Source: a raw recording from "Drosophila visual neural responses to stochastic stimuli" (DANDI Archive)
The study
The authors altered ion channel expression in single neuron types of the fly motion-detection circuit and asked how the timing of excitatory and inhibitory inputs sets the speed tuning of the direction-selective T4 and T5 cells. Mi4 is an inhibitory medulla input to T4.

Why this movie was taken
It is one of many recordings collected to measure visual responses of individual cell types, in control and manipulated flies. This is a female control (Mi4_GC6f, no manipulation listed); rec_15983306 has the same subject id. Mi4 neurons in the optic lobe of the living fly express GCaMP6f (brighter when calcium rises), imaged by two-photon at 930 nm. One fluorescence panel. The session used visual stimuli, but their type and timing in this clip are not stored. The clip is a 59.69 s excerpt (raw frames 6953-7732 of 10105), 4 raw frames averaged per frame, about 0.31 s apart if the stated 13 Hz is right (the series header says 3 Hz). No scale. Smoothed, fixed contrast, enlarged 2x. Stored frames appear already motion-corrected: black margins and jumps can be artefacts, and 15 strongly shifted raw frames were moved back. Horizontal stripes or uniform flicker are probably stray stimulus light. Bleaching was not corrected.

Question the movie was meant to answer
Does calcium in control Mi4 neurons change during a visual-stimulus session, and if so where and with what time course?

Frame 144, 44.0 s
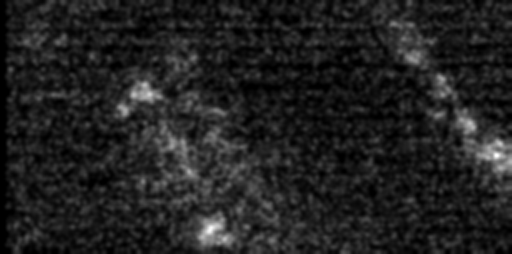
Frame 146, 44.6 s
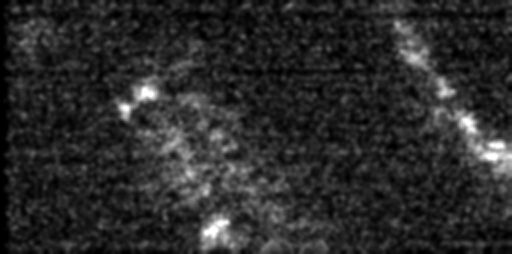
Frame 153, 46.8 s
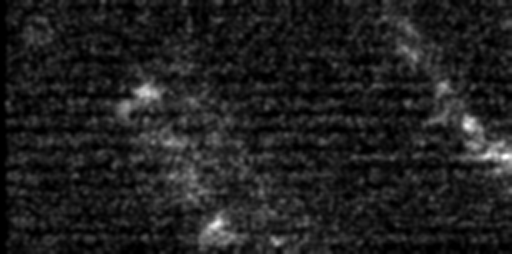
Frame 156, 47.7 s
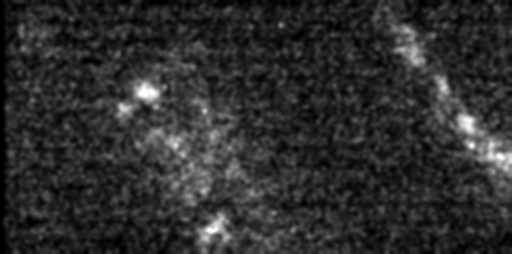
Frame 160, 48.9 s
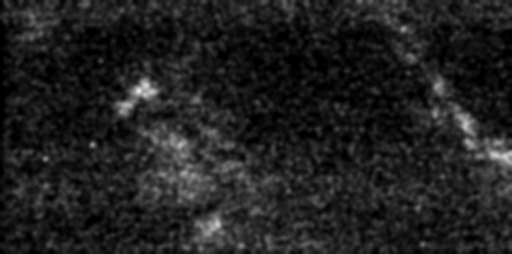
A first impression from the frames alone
Abrupt lasting step in Mi4 fluorescence at the fifth striped interval. Frames: from 43.1 s the far row climbs past every earlier peak in about 1.5 s, and much of the gain lasts to the end. The notes give about threefold for the middle arbor against about 1.1-fold for the bright pair. The same striped condition had produced far smaller rises four times before. Inference: an arousal or locomotion-related change, altered tonic drive, or arbors moving into the focal plane. A lasting rise at output terminals could strengthen tonic inhibition of T4.

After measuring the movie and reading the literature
Mi4 calcium signal jumps and stays high
In one control fly, the glow that reports calcium in Mi4 neurons about doubled in one row of arbors within roughly two seconds and stayed high to the end of the clip; a real calcium rise is likelier than a small focus shift, but neither focus nor the fly's behaviour was recorded.

The tests that would settle the cause cannot be run here: there is no structural marker, z reference, behaviour record or stimulus log. What follows separates what is seen from what is inferred.

Seen. Mi4 cells inhibit the T4 motion detectors. In this control fly the far row of arbors brightens modestly in each striped interval for 43 s and falls back in the flicker between. In the fifth striped interval it climbs further, and in all 23 of 23 far-row tiles every later period stays above every earlier period of the same kind (about twofold). The near row takes part more weakly: 35 of 57 tiles, about 1.4-fold. The bright pair does not (0 of 9). The middle arbor gained 2.5-3.4 times, and its rise of 131 units compares with 40-52 in four earlier intervals. The first reader's observation is confirmed, for one event lasting at least 16 s before the excerpt ends.

Artefacts. Averaging, smoothing and fixed contrast cannot make a region-specific step, and stray light was subtracted row by row. A laser or gain change would lift the bright pair too. Sideways offset returns to zero while the signal stays high.

The serious rival is a small axial shift. The tissue moved about 2 s before, fine side branches are seen mainly afterwards, the far-row pattern drifts by interval 6, and the bright pair itself is 1.18-fold brighter there. Against it, no tile of 89 falls consistently, the row keeps its width, and nine earlier displacements of 4 pixels or more produced no step. I give a real calcium rise about 65% and an axial shift about 25% as main cause; a mixture is plausible. Whether the rise adds to the visual response or scales it is unresolved: the regions disagree.

None of five other clips, one from the same fly, shows a comparable lasting rise (0 of 5).

Inferred. A change of behavioural state is the likeliest trigger, at about 40% overall; a changed stimulus is not excluded. Strother et al. 2018, recalled but not opened, reports state-dependent Mi4 baseline; other papers cite it for state modulation. The nearest paper opened shows serotonin causing lasting basal rises in L1 and L2 terminals. Movement during arousal also shifts tissue, a hazard documented in mice. The source paper could not be read.

In sum: a real fluorescence step, probably calcium, most likely an instance of known state modulation. What remains new is at most its abrupt, unprompted time course in one fly. The claim of stronger T4 inhibition is untested.

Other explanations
1. Axial (z) shift as main cause, about 25%. FOR: tissue displacement of -5 display px at frame 136, about 2 s before; an offset of 1-1.6 px through 140-150; side branches, pattern drift and the interval-6 brightening of the bright pair. AGAINST: offset gone by 161-175 while signal stays high; two rows about 250 px apart gain and 0 of 89 tiles fall consistently; earlier displacements as large (frames 50, 62, 63, 70, 71, 73, 95, 132, 133) gave no step. The 'dip' in the bright pair at 140-148 that I first counted for this rival is ordinary: 39% of earlier 9-frame windows are as low. A mixture with calcium is plausible.
2. A different stimulus from interval 5 on, about 10%; this would be real calcium of another origin and is counted inside the 65% where it is the trigger. FOR: timing not stored; onset follows stripe onset. AGAINST: stray-light profile and about 10 s cycle broadly unchanged, level stays up in flicker. Stimulus content is invisible here.
3. Laser or detector gain, under 2%: bright pair 1.06x, background 1.06-1.11x.
4. Stray light, under 2%: same-row background removed; empty tissue goes from 6 to 8-9 units.
5. Data handling, under 2%: 4-frame averaging, 1 px smoothing and display contrast are constant through the clip and cannot create a region-specific step; the earlier motion correction could only move or blank pixels, and blanking is confined to a few early frames. The excerpt limits 'lasting' to the 16 s before the clip ends. Bleaching has the wrong sign; no splice seen at 136-160.

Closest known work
Nearest paper opened: PMC7485980 (passages). Serotonin raises basal GCaMP6f calcium in L2 (1.73 dF/F) and L1 (0.98 dF/F) terminals for the rest of the recording. Same: lasting basal rise of similar size in optic-lobe terminals. Differs: applied drug, lamina cells, no spontaneous event.
PMC9651947 (opened, passages): walking modulates visual projection neuron gain, with a red structural channel showing it is not motion; different cells, mostly suppression.
PMC4443275 (opened, passages): an octopamine agonist enhances responses of the motion-sensitive H1 neuron; different neuron and method.
PMC7318612 (opened, passages): axial shifts alter synaptic fluorescence in behaving mice; the artefact that rivals this reading.
PMC13211874 and PMC10188239 (opened, passages): background only.
Lead, not opened: Strother et al. 2018 PNAS, 'Behavioral state modulates the ON visual motion pathway of Drosophila' (PMC5776785 tried, not available). From memory it reports state-dependent baseline and tuning in T4 inputs, especially Mi4, with octopamine raising Mi4 excitability. Title confirmed by citations, content not. If as remembered, what is left as new is only the abrupt, unprompted time course in one fly.

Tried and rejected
Gain or laser change (bright pair nearly level). Lasting in-plane drift (gone by frames 161-175). Bright-pair dip as a sign of refocus (withdrawn: 39% of earlier windows as low). Additive-only rise as strong evidence (weakened: far top contradicts it). Left-margin width as a movement tracker: slow drift from 5 to about 8 px, frame noise 1.5 px, no clear step. Pre-step residual correlations first failed on missing values, rerun in a check. Lower side branch not measurable beside the bright row. Order of onset between regions: fits too uncertain, one failed.

